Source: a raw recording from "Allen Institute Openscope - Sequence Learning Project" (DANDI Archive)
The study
Head-fixed mice on a running wheel passively watch three 2 s greyscale natural movie clips (A, B, C) while two-photon microscopy images visual cortical areas. Random-order sessions come before and after training on the repeated sequence A-B-C. The collection was made to ask whether cortical neurons come to predict a learned sequence, and whether this is common to several areas.

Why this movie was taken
It is one excerpt of many, not chosen for its content, from a random-order session with three earlier training sessions on record, 45 min in. Awake male mouse, 137 days, Cux2-CreERT2;Camk2a-tTA;Ai93(TITL-GCaMP6f); primary visual cortex, 171 µm deep. GCaMP6f in upper-layer excitatory neurons brightens when a cell fires. Left: fluorescence. Right: same field as dF/F over each pixel's median in this clip, black 0%, white +40%; flickering speckle is noise. 142 frames, 0-59.33 s, about 0.42 s apart, each averaging 4 raw frames; motion-corrected, smoothed; 1.2 µm pixels. Onsets (s): B -1.2, A 0.8, B 2.8, C 4.8, A 6.8, B 8.8, A 10.8, grey 12.8-18.8, B 18.8, C 20.8, grey 22.8, B 24.8, C 26.8, C 28.9, A 30.9, C 32.9, A 34.9, grey 36.9, C 38.9, grey 40.9, A 42.9, C 44.9, grey 46.9-54.9, B 54.9, A 56.9, grey 58.9. Running: mean 16 cm/s in 0-3 s, then 0.

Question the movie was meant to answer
Which cells change fluorescence, when, and is this related to the clips, grey screen or running?

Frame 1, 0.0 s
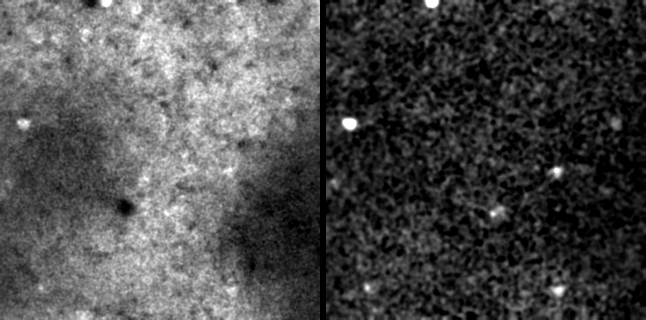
In layer 2/3 of primary visual cortex, excitatory pyramidal neurons receive visual input, largely by way of layer 4, along with recurrent and feedback input and signals linked to arousal and locomotion. When one of them spikes, calcium enters through voltage-gated channels and GCaMP6f brightens, then fades over several hundred milliseconds. Each signal therefore reports recent firing rather than single spikes. The clips and grey periods now come in random order, so the excerpt can show which neurons follow a particular clip, grey onset or running. One pass cannot show whether training left a prediction of A-B-C.

At this moment the mouse is running and clip B has been on for about 1.2 s. Activity is sparse: two soma-sized spots are strongly above their own medians, a few others are moderately raised, and most of the tissue stays at the noise level. One of the moderate signals is a compact spot beside a fainter patch, perhaps a soma with a neighbouring cell or process. The active cells are scattered rather than clustered, as expected in mouse V1, where neighbours often differ in tuning. The broad dim regions in the raw fluorescence are probably shadows of overlying vessels, not silent cortex. Clip B and running coincide here, so neither can yet be credited.

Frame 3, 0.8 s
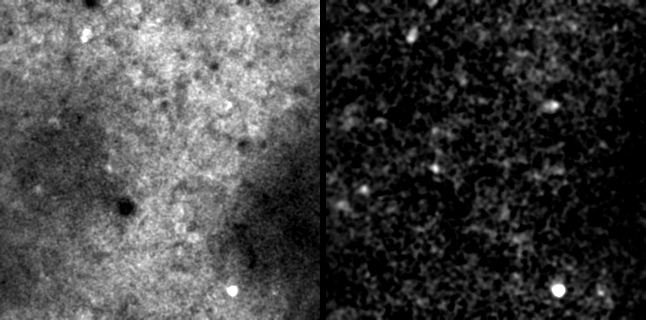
Different pyramidal cells take turns being active through the last part of clip B, while the mouse keeps running. The two strongest cells at the start fade within about 0.8 s, as expected for a short burst of spikes followed by calcium clearance. A neuron at the edge of the right-hand shadow peaks at 0.4 s, about 1.6 s into B, and has mostly faded by 0.8 s. A lower cell that was only moderately raised climbs by 0.4 s and stays strong, so it probably fired repeatedly. Near the top, a triangular soma with a short process flares at 0.4 s and is mostly gone by 0.8 s, while a ring-shaped soma, its nucleus excluding the indicator, brightens more gradually.

Diffuse signal, largely neuropil, also crests at about 7% above its median at 0.4 s and has more than halved as B gives way to A, so shared input to the local network is falling. Clip A starts only at 0.8 s, so the cells already up at 0.4 s cannot be responding to it; late features of B, running or spontaneous firing remain possible. Landmarks stay in register, so any movement of the tissue is small.

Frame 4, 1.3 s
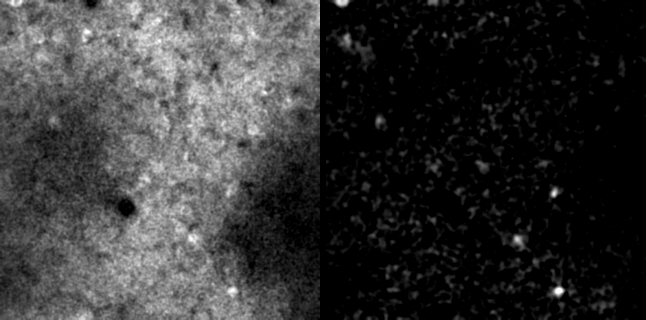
The set of active pyramidal cells changes almost completely as clip A reaches about 0.5 s, while the mouse still runs. Three cells bright at A onset, including the upper-right soma and the one near the top, drop close to noise level in one step. The strong lower cell persists but is smaller and weaker, consistent with calcium clearing as its firing slows. Two cells brighten in the lower right half, one of them at a soma already visible in raw fluorescence, and another at the upper left corner.

These rises are late enough to be early responses to A, since V1 spikes within about 0.1 s and GCaMP6f follows quickly, but later A presentations must test this. The diffuse signal also falls across the field, from nearly 3% above its median to about 2% below. Such a joint change probably means less synaptic and axonal activity in the local neuropil as the input changes from B to A. Static landmarks stay in register through the fall, which argues against a large depth shift, although a small one during running cannot be excluded.

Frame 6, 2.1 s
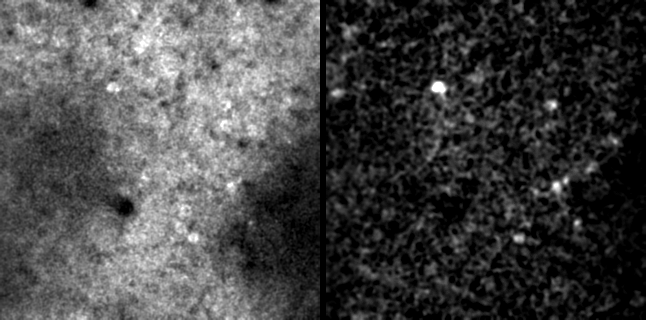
Midway through clip A, one layer 2/3 pyramidal neuron probably fires a strong burst while the shared neuropil signal swings down and up. At 1.7 s almost the whole field drops below its median, by about 4%, leaving one clear cell and one weaker one. By 2.1 s diffuse signal is about 4% above its median, both of those cells have faded, and the upper-left neuron is now the strongest signal, with a matching bright soma in raw fluorescence. It could be following a later feature of A, but one pass cannot show that.

Two lower-right neurons seen at 1.3 s dim at 1.7 s, then brighten again at the same places. Repeated bursts on the field-wide dip and rebound can explain this, because GCaMP6f often clears within one step here, so they stay candidates for responding to A. The lowest cell does not return. A row of spots along the shadow's edge could be a dendrite or several small cells. Tissue landmarks stay in register through the swing, so local activity is a likelier cause than depth movement, although running could still contribute.

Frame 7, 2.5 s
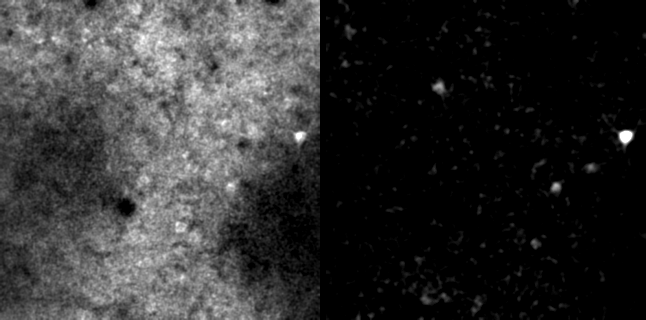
One layer 2/3 pyramidal neuron, near the right edge of the field, becomes by far the strongest signal late in clip A. Its bright triangular soma and short processes stand out in both raw fluorescence and dF/F, with the soma more than doubling its fluorescence, consistent with a burst whose calcium also rises in the proximal dendrites. Clip B starts only at 2.8 s, so this cannot be a response to B; a late feature of A, running or spontaneous firing remain possible.

Most of the tissue falls about 4% below its median again, so the shared neuropil input is low just as this cell fires. Its burst is therefore a private event rather than part of a general rise. Landmarks keep their places and their sharpness, and no measurable loss of tissue structure accompanies the fall, so a depth shift is not needed to explain the bright neuron.

The upper-left neuron drops by half within 0.4 s, as expected of calcium clearance once spiking slows. The cell beside the right-hand shadow weakens but persists, while its upper-right neighbour disappears.

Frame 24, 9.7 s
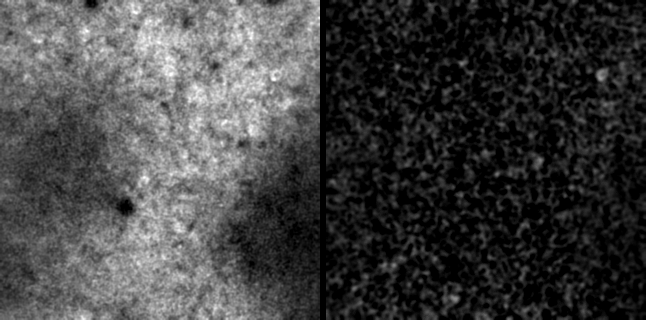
Once the mouse stops running, at about 3 s, activity in the layer 2/3 pyramidal neurons becomes sparser, but it does not stop. The right-edge neuron stays strong into the start of B and fades by 3.8 s. At 4.2 s, 1.4 s into B, the neuron at the edge of the right-hand shadow fires strongly, with weaker cells near the bottom and a field-wide rise in diffuse signal. The same neuron was bright late in the running B, so it probably follows that clip and does not require locomotion. A bottom-edge cell flares late in C, at 6.3 s. Locomotion increases V1 pyramidal responses in other studies (PMC5030095), so losing that drive may still explain the sparser activity.

The second A gives a first test. The right-edge neuron is silent at 8.4 s but rises to about a quarter above baseline at 8.8 s, 2 s after A began, which weakly supports a link to late A. A lower-left soma is active at 8.4 s, and an upper-right ring-shaped soma bursts at 8.8 s.

In the third B, the cell above the shadow fires near onset, as it did in the second, with a lower-left cell. By 9.7 s diffuse signal is about 3% up, so a shared neuropil response to B gains support.

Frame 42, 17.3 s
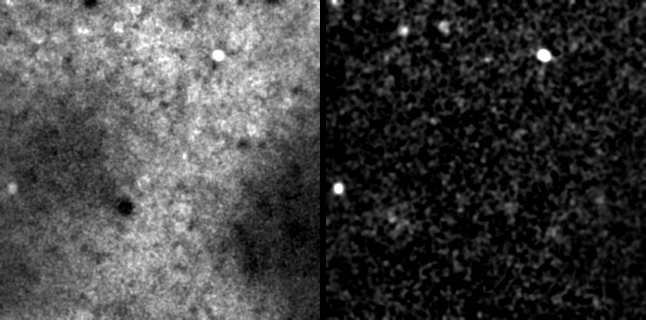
Clips recruit the same layer 2/3 neurons again, and grey screen does not silence the rest. At 10.1-10.5 s, 1.3-1.7 s into B, the shadow-edge neuron fires for the third B in a row, so it is now a good candidate for a late feature of that clip. A top-edge soma is up with it. Early in A, one of the lower-right neurons active early in the first two As brightens again. Late in A the right-edge triangular neuron bursts, more than doubling its fluorescence at 12.6 s and still bright at 13.0 s as grey begins. Three As have now ended with this cell active, and twice the mouse was still, so running is not required.

About 0.7 s into grey, diffuse signal drops slightly, then partly recovers by 17.3 s with no clip, so internal fluctuations add to any visual drive. In grey a left-edge soma is up at 13.5 s, at noise at 14.7 s, then strong at 16.0 and 17.3 s, suggesting repeated bursts. A lower right-edge neuron joins it at 16.0 s. A top neuron bursts at 16.8 s and an upper-right neuron at 17.3 s. These rises begin well after grey onset, so they are probably internally driven.

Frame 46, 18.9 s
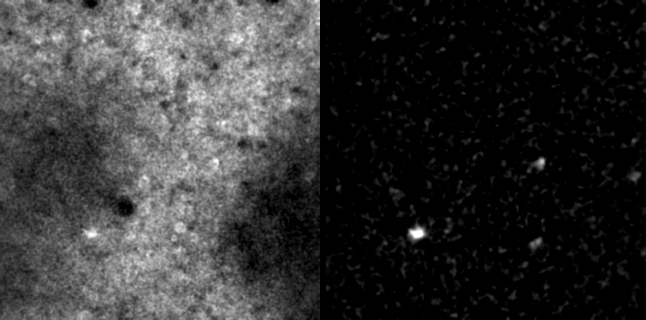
The layer 2/3 pyramidal neurons keep passing activity from one cell to another through the end of the grey screen, again with the mouse still. The upper-right neuron's burst ends first: it dims at 17.7 s, is weak by 18.1 s and gone by 18.5 s, as expected when spiking stops and calcium clears. The left-edge neuron brightens again at 17.7 s, consistent with further spikes, then fades by 18.9 s. The lower right-edge neuron rises with it at 17.7 s and decays over the next second. The two were also up together at 16.0 s, so they may share an internal input.

Diffuse signal drops broadly after 17.7 s, while the screen is still grey, which supports internal fluctuations in the neuropil.

By 18.9 s a lower-left soma is the strongest signal and two other cells are moderately raised, with B barely begun. The lower-left soma was already faintly up at 18.5 s, so its activity probably began before B. Of the other two, the cell above the right-hand shadow also rose at the start of the previous two Bs, so it may be an early response to this clip. No field-wide response to B is visible yet.

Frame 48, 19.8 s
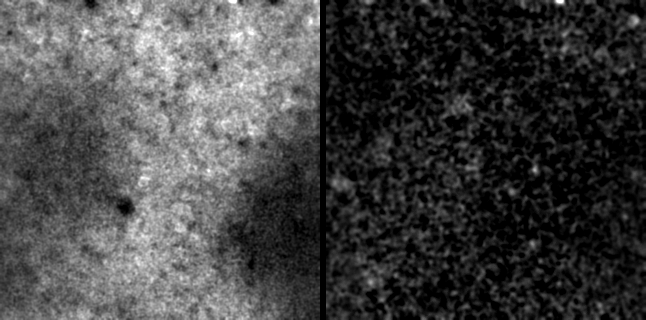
Clip B again engages the layer 2/3 network through shared activity, together with a few cells seen in earlier Bs. Diffuse signal, about 2% below its median as B began, is 2% above it at 19.4 s and nearly 4% above at 19.8 s, 1.0 s into the clip. All three earlier Bs were raised around the middle of the clip or soon after, so a neuropil response to B is now the simplest reading. In mouse V1, neuropil follows visual stimuli more reliably than neighbouring somata do (PMC5519560). Some internal rebound from the low at the end of grey may add to it.

The lower-left neuron that was strongest at 18.9 s falls to a trace within one step, consistent with its spiking ending and calcium clearing. Another lower-left cell rises at 19.4 s, as it did early in the previous B. A neuron beside the right-hand shadow peaks at 19.4 s and fades by 19.8 s, while its upper neighbour declines throughout. At 19.8 s the top-edge soma that was up in the previous B flares again, and one near the upper-right corner rises moderately. Landmarks stay put with the mouse still, so these changes are probably neural.

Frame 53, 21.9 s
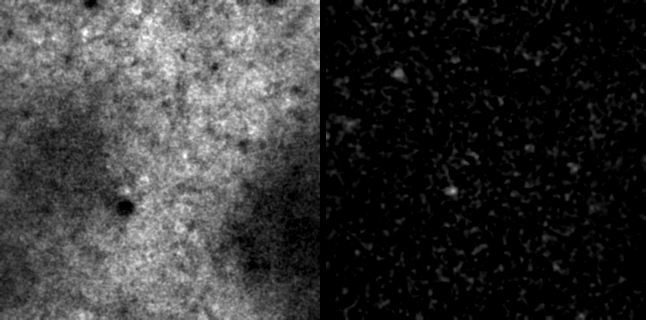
Clip B brings the same shadow-edge neuron to fire for the fourth time, about 1.4 s after clip onset, so this cell probably follows a particular late feature of B. Weaker cells near the bottom flare with it, including ones seen at this phase in earlier Bs. The top-edge soma, up in the step before, dims but does not vanish, repeating the top-then-shadow order of the previous B. At 20.6 s a close pair at upper left lights up together and is gone by 21.0 s, suggesting brief bursts; shared input is possible.

The strongest neuron, in the upper middle, peaks at 21.0 s, just after C starts, then fades over about 0.9 s. It was already up at 20.6 s, so C probably did not start its activity, although it may have added spikes.

Diffuse signal stays near 4% above its median at 20.2 s and drops just below it by 20.6 s, with B still on. It had also begun to fall late in the preceding B, so the neuropil response is transient and peaks before the clip ends. By 21.9 s, mid-C, only two modest somata stand out. The upper-left one also rose at about this phase of the first full C, making it a tentative C candidate.

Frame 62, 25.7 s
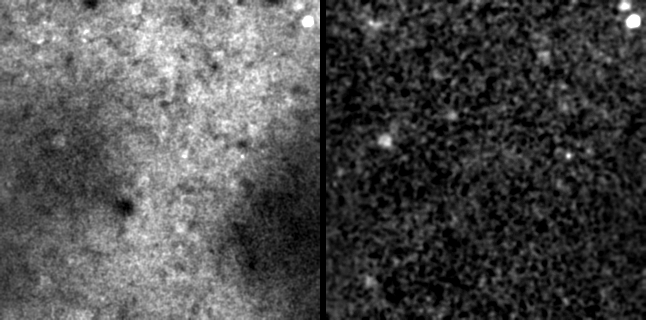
Clip B again brings a broad rise in fluorescence among these layer 2/3 neurons, now with strong bursts in two neighbouring cells. Late in the preceding C, a bottom-edge cell fires 1.5 s after clip onset, the same phase at which it fired in the first full C. About 0.3 s into grey a lower-left neuron flares, then fades over the next 0.8 s. The same cell fires early in B, here at 25.2 s and in the two Bs before, and rose slightly at the first grey onset. It may respond to the change of scene rather than to grey itself.

By 24.4 s, still in grey, diffuse signal is recovering slightly. It grows after B begins at 24.8 s and is about 6% up everywhere by 25.7 s, the same phase as in earlier Bs. That strengthens the case for shared neuropil input to B, on top of internal recovery.

One upper-right neuron is already bright as B begins and peaks at 25.2 s; its neighbour flares at 25.7 s as the first weakens, probably in response to input they receive at different times. A ring-shaped soma in the left shadow also brightens. Landmarks stay sharp, so a depth shift is not needed to explain these rises.

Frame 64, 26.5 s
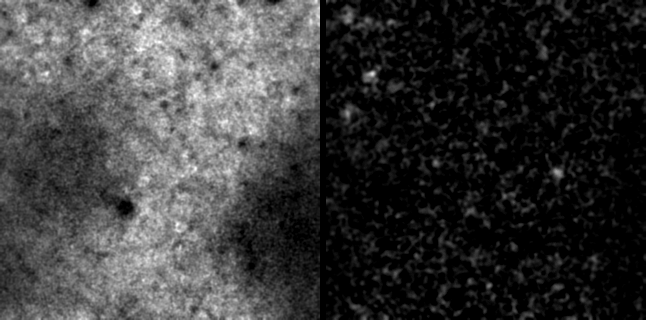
Clip B's shared rise in the layer 2/3 network subsides before the clip ends, while the shadow-edge neuron fires on schedule. It rises at 26.1 s, 1.3 s into B, as it has in every B so far, though less strongly this time, and is dimmer at 26.5 s as calcium clears. The top-edge soma is up in the same step, again near this phase. Diffuse signal is still about 5% up at 26.1 s and back at its median by 26.5 s, 1.7 s into B. The earlier Bs also fell late, so the neuropil response looks transient with a mid-clip peak.

The later of the two upper-right cells keeps about a third of its signal after one step, the usual pace for a burst clearing here, and the earlier one is already fading. Their decline needs no movement of the tissue, whose landmarks stay in register.

At 26.1 s scattered neurons are moderately up, including ones in the left shadow and lower middle. One at bottom centre also rose at this phase in two earlier Bs. An upper-left soma rises weakly by 26.5 s, before C begins.

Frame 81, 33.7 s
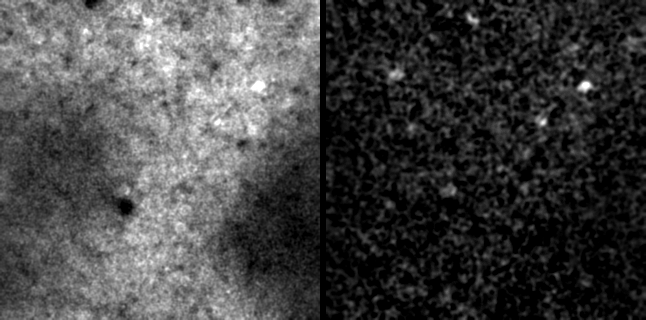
The layer 2/3 network gives one exceptionally strong burst and several clip-locked ones across three Cs and an A. A central neuron fires at 28.6 s, late in the first C, so strongly that calcium fills its soma and several branching dendrites. It stays bright into the repeated C and is gone by 30.3 s. The bottom-edge cell fires 1.4-1.8 s into the first C and 1.4 s into the second, as in two earlier Cs, so it probably follows a late feature of this clip. The upper-left C candidate is up 0.6-1.0 s into all three Cs.

Just after A begins, the two lower-right neurons and a bottom-edge cell are up, matching earlier As. By 32.4 s nearly all cells are at noise, then the right-edge triangular neuron bursts again at 32.8 s, 1.9 s into A, with the mouse still. It has fired at this phase in all four As.

At 33.7 s an upper-right neuron fires with a weaker neighbour. Diffuse signal is low in A, then about 3% up 0.8 s into the third C, as in the second, but it barely moved in the first. Clip phase therefore shapes these swings, while internal state probably sets their size.

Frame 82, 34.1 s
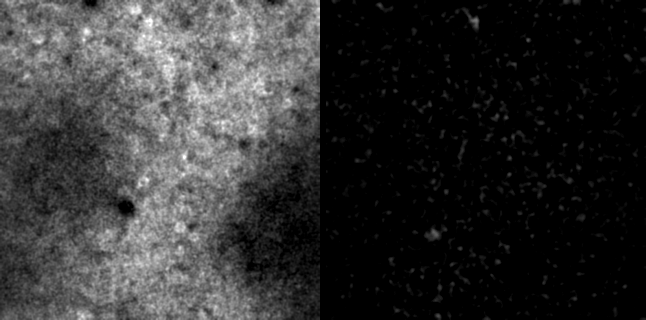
The layer 2/3 field loses nearly all its raised signal in one step, about 1.2 s into clip C, probably because the shared visual drive early in this clip has passed. Diffuse signal goes from about 3% above its median to more than 3% below. Most earlier Cs also had a small early rise that faded in the second half of the clip, though this fall is the steepest. The upper-right neuron drops to about a third and its weaker neighbour to about a quarter of their signal within 0.4 s. That is the usual pace here, where a typical burst keeps only about a third of its peak after one step.

The tissue keeps its fine structure through the fall and the mouse is still, so neurons and neuropil falling quiet explain it better than movement in depth. Reduced input or active inhibition could both contribute, but only excitatory cells are labelled, so inhibition cannot be seen.

A top-edge cell persists, slightly dimmer; it also rose about 1 s into two earlier Cs. A weak patch appears below the central vessel. The upper-left C candidate is gone, consistent with the brief rise it has shown at this phase in each C.

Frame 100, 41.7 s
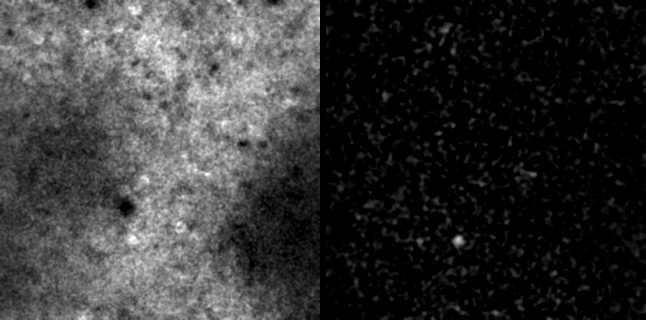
Individual layer 2/3 neurons again fire at fixed points in the clips. About 1.7 s into A, at 36.6-37.0 s, the triangular right-edge neuron fires while diffuse signal is nearly 5% below its median. It is the same cell, in the same place and with the same shape, that has fired late in all five As so far. Most of these came with the mouse still, so it follows the end of A rather than running. Its burst is smaller this time, so the response varies in strength.

In the following grey, a ring-shaped upper-right soma is modestly up. Diffuse signal recovers slowly while staying below its median, then rises above it only as C begins, reaching about 2% at 39.6 s, 0.7 s into the clip. A small early response to C therefore adds to internal recovery. The upper-left C candidate is up at the same time, and the bottom-edge cell rises 1.5 s into C, both at their usual phases. The shared signal has fallen again by then.

At 41.7 s, again in grey, a soma just below the central vessel is bright in both views, probably after a burst. It was up once before in B, so it is not tied to grey.

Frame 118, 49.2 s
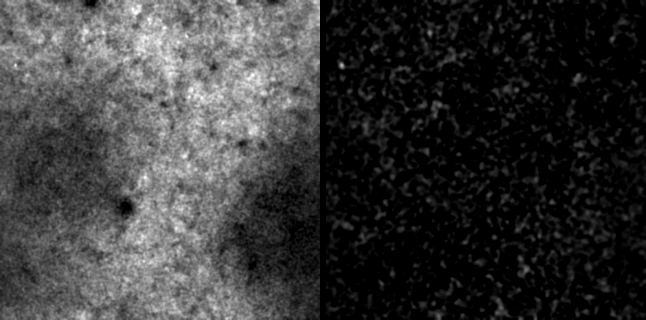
Clips A and C now call up known neurons in order, and one cell flares in grey. As A begins, a lower-right pair and the bottom-edge cell at left are up, peaking at 43.3 s; all three have fired at this phase before. Each step averages about 0.4 s, so the earliest signal can already include a response. By 1.3 s into A they are near noise and a left-edge soma is strongest, with a neighbour rising toward it; the left-edge soma was also up at this phase in two earlier As. At 44.6 s, 1.7 s into A, the right-edge triangular neuron fires strongly, as in every A so far.

Diffuse signal dips late in A, then rises to 3% above its median 0.5 s into C and falls back by 1.8 s. Most earlier Cs peaked near the same phase, so a small neuropil response to C is likely. The bottom-edge C cell fires 1.4 s into this clip, again on time.

At 1.1 s into grey, a top neuron flares alone, its soma bright in both views, then is gone by 49.2 s. It has also fired in three earlier grey periods and not mid-clip, so it may prefer the blank screen, although internal drive is possible.

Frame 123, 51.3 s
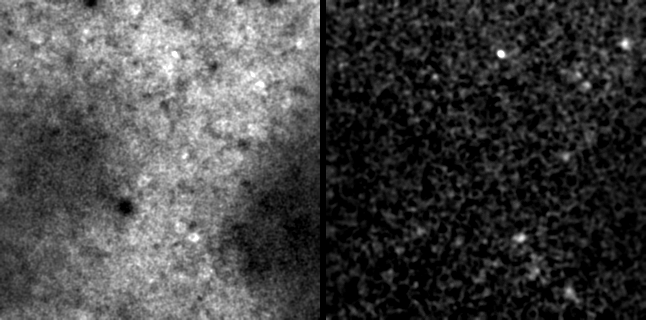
During the grey screen, layer 2/3 pyramidal neurons again move from near silence to scattered bursts, with the mouse still and no clip for over two seconds. These bursts are probably driven by recurrent, feedback or arousal-related input. At upper left, one neuron is up at 49.7 s and a neighbour just below it carries the signal to 50.5 s, both at noise by 50.9 s. A neuron near the bottom, left of the right-hand shadow, rises from 49.7 s, peaks at 50.5 s and dims at 50.9 s, as expected for a burst followed by calcium clearance; the weaker signal beside it at 51.3 s is probably a neighbour.

At 51.3 s, 4.4 s into grey, several cells are up together: an upper-right soma already rising at 50.9 s, a compact upper-middle one and one of the ring-shaped somata in the lower middle, a cell that usually fires early in A. It can therefore fire without its clip. Diffuse signal rises to nearly 4% above its median at the same moment, too late for an offset response. Tissue structure does not change with it, so an internally generated shared event is the likeliest reading.

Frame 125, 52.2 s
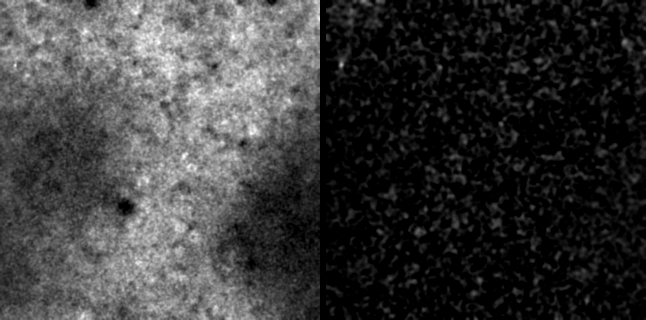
The layer 2/3 network drops out of its brief multi-cell active state while the screen stays grey and the mouse stays still. The compact upper-middle neuron dims by 51.8 s and is gone by 52.2 s, as expected when spiking stops and calcium clears. The upper-right soma falls to a trace, and the lower-middle cell drops to noise in one step.

Other neurons are briefly up at 51.8 s: one at upper left, one at lower left, and two adjoining spots above the right-hand shadow, close to a weaker signal seen at 51.3 s. Only the upper-left cell remains clear at 52.2 s, dimmer. With no clip change for five seconds, internal drive is the likeliest source of these short bursts.

Diffuse signal also falls, from nearly 4% above its median to almost level with it, over the same second. Cells and neuropil thus rise and fall together as one short event. The tissue keeps its fine structure throughout, which favours a transient of network activity, perhaps linked to arousal, over movement of the focal plane. Arousal itself was not measured here.

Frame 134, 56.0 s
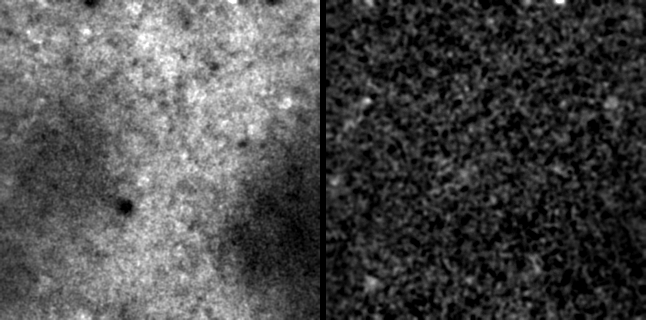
Layer 2/3 neurons fire in relay through the end of the grey screen, and clip B then brings another shared rise, with the mouse still. A round soma above the right-hand shadow is intense at 53.0 and 53.4 s and gone by 53.9 s. Left- and lower right-edge cells rise together from 53.4 s; by 54.7 s only the right-edge cell leaves a trace. The same pair fired together in the first long grey, so they probably share an internal or grey-linked drive. The top neuron seen in four earlier grey periods is bright at 54.7 s, just before B.

Diffuse signal is still low then, but nearly 4% up at 55.5 s and almost 6% at 56.0 s, 1.1 s into B. All five Bs since running stopped have risen at this phase, and this rise had not begun in grey, so a neuropil response to B is well supported. The cell above the shadow and the lower-left cell fire at B onset, as in most earlier Bs.

An upper-left neuron bursts at 55.5 s, then fades. The top-edge soma is bright at 56.0 s, in the same place and near the same phase as in the three preceding Bs.

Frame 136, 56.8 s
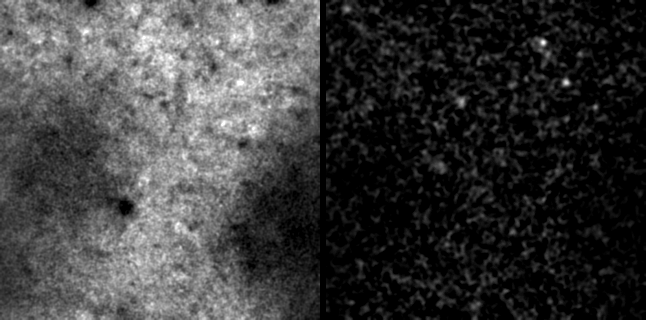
Late in clip B, the layer 2/3 network repeats an order of firing seen in earlier Bs, strong evidence that single cells follow this clip. The top-edge soma bright at 56.0 s has nearly faded by 56.4 s, 1.5 s into B. The neuron at the edge of the right-hand shadow then flares intensely, with weaker cells nearer the bottom. This same shadow-edge cell has fired 1.2-1.7 s into all six Bs, while running and while still, and hardly at any other time. Several of the bottom cells also recur at this phase. They probably respond to visual features that arrive in this order, relayed through layer 4 and local connections.

Diffuse signal falls from nearly 6% at 56.0 s to about 1% above its median at 56.8 s. Most earlier Bs also peaked mid-clip and fell before the end, consistent with a transient neuropil response.

The intense neuron fades within 0.4 s, fast but within the range of other bursts here, and tissue structure is unchanged, so its spiking probably just stopped. Three small upper cells rise at 56.8 s, just before A, so A cannot explain them.

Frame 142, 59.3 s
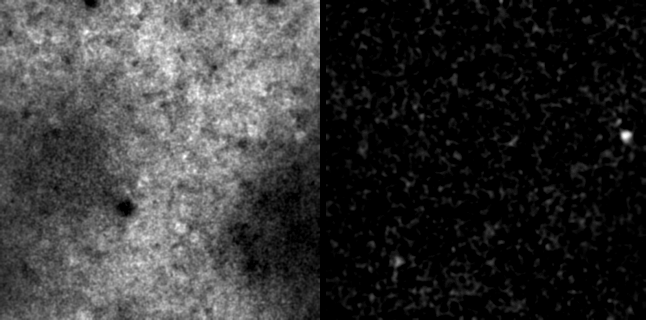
Clip A brings brief bursts in a few layer 2/3 neurons while the shared signal stays low and the mouse still. At 0.3 s into A the two lower-right neurons are modestly up, as early in nearly every A. At 0.7 s three upper neurons light up together, bright in both views. Shared drive from a feature of A is plausible, but one had been weakly up before A, and they were not seen together in earlier As. They dim at different rates over the next second, as spiking stops and calcium clears.

The right-edge triangular neuron rises at 58.5 s, more than doubles its fluorescence at 58.9 s and is dimmer 0.4 s into grey. It was already rising before offset, so grey did not start it. This is its seventh burst in seven As, always 1.7-2.0 s after onset, so it reliably follows the end of that clip. Small signals early in two Bs show it is not perfectly selective. A different neuron lies below it at the right edge and fires in grey.

The reliable timing shows a sensory response to A. It could not separate that from a learned prediction of what follows, because the order here is random.

